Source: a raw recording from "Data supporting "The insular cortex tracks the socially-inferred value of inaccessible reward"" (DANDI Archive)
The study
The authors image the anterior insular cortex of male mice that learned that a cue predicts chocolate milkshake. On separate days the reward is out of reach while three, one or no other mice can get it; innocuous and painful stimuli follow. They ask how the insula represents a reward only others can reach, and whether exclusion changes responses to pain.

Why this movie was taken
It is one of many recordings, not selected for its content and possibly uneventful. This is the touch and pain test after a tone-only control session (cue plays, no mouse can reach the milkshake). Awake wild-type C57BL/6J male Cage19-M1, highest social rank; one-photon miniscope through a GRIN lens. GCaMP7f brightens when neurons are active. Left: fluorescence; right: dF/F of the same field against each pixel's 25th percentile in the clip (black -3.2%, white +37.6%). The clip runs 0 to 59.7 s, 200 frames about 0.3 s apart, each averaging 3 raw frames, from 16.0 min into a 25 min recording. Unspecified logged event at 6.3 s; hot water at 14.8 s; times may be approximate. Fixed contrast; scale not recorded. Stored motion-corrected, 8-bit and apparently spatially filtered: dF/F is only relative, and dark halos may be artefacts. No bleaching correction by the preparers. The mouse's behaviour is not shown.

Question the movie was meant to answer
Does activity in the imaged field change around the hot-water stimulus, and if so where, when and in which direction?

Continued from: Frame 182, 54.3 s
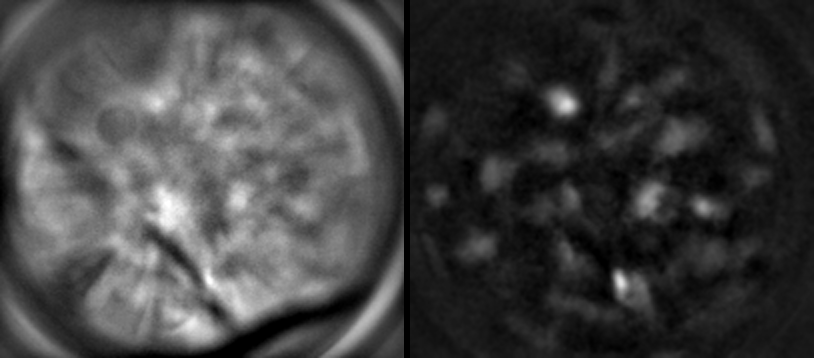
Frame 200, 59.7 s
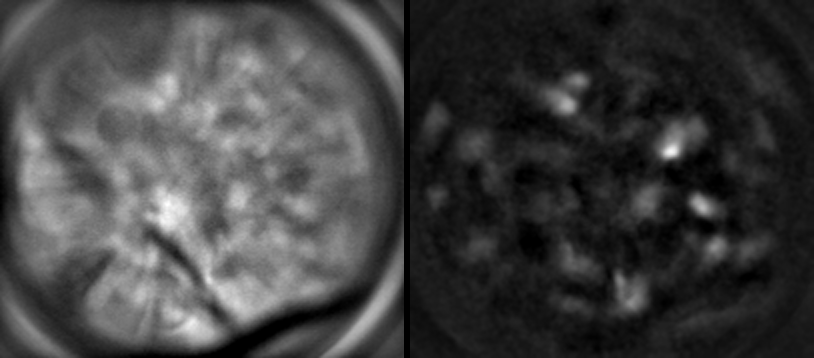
The insula ends the clip still handing activity between neighbours, 39.5 to 44.9 s after the logged hot water. The compact cell beyond the central source climbs until about 57.0 s, in raw fluorescence too, then dims as firing probably slows. One of the two broad patches strengthens until about 57 s, while a soma-like core at its edge climbs steadily and outshines it from about 57.9 s, becoming the strongest source. At least one neuron therefore contributes there, though the blurred remainder could be neuropil or deeper cells. Near the other patch, a compact source emerges by 58.5 s.

Across the field, the compact cell dims as a neighbour joins by about 57 s. The vessel-side lobe brightens until about 56.7 s and outlasts its fading partner, supporting two cells. One far-side source flares for about a second near 56 s, a short burst.

Overall, this single trial shows turnover before and after the water. The clearest widening of activity came around the unspecified event, from about 6 to 9 s; after the water a few cells rose and many faded, with no network-wide rise, and the two early heat candidates remain unproven without repeats.

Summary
The anterior insula combines signals from the body with what the animal expects and values. Its neurons take in calcium as they spike, so each GCaMP7f glow reports recent firing. Throughout the minute, small sets of neurons took turns being active while most of the field stayed near baseline. Two compact neurons and one member of a nearby group led at 0 s, the rest of that group beside the thin vessel by 5.1 s. The widest recruitment came around the unspecified event: between about 6 and 9 s the share of the field more than 8% above baseline grew from 4.0% to 7.2%, the largest such step in the clip, and central cells led by 12.6 s. Those cells were already dimming before the hot water at 14.8 s. A lobe of the central chain then climbed from 15.0 s, and a neuron between the vessels from 15.6 to 18.3 s. Later leaders included a very bright cell at 24 to 28 s, an inward-moving row at 31 to 38 s, three strong cells near 44.7 s, two others near 51.6 s, and a soma-like source from 57.9 s. Many cells ramped over 1 to 3 s, probably through repeated firing. They then faded with time constants of roughly 4 to 11 s, slow for this indicator, so dimming may follow calcium clearance as much as falling firing. Local excitation and inhibition, or separate inputs, could produce this turnover.

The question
The movie answers this partly. Activity did change around the hot water, but in mixed directions and without a network-wide rise. The central pair and the compact cell beyond it were dimming from about 13.2 s, and vessel-side cells from earlier, so their decline is not attributable to heat. From 15.0 s a lobe at one end of the central chain rose from about 7% to 35% above baseline, and from 15.6 s the neuron between the thin and large vessels rose from baseline to 29%; these are the best heat candidates. About seven sources began rising within 2 s of the water, somewhat more than is typical here, but similar or larger waves occurred around 6.3 s, before the water, and near 23 and 28 s, long after it. The active area did not grow after the water and shrank between about 17 and 20 s. Two other mice tested with hot water in this study also showed no burst of onsets. One trial, an approximate stimulus time and unseen behaviour leave a heat response unproven and a weak one not excluded. Skin temperature is mapped mainly in posterior insula (PMC9946826), so a weak anterior response would not be surprising.

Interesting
1. Several distant cells began to rise within about half a second of one another at 6.6 to 7.2 s, just after the unspecified event, although the first of this wave started 1 to 1.5 s before its logged time. This could mean a shared drive from the event, arousal or movement. I am fairly sure of the wave, but unsure of its cause. Identifying the event, with synchronised behaviour video and repeated trials, could test it.

2. Adjacent sources often traded activity, as in the central chain (15.0 to 18.3 s) and the row (33 to 38 s). This could mean local competition or sequential recruitment. I am fairly sure of the handovers, but unsure of their cause, since overlapping cells and filtering complicate them. Two-photon imaging, cell extraction and shuffled-timing controls on longer recordings could test it. Some cells also jumped within 0.6 to 0.9 s (0.6 to 1.2 s, 28.5 to 29.4 s) while most ramped, perhaps from different firing patterns.

3. Curved bands and vessel-border streaks came and went (7 to 9, 13.2 to 14.4, 19.2 and 38 to 41 s). The field did not shift or lose sharpness with them, so bulk brain movement is unlikely; vessel-diameter changes or elongated, out-of-focus cells remain. I am unsure which. Pupil tracking and a calcium-independent or vascular reference channel could separate these causes.

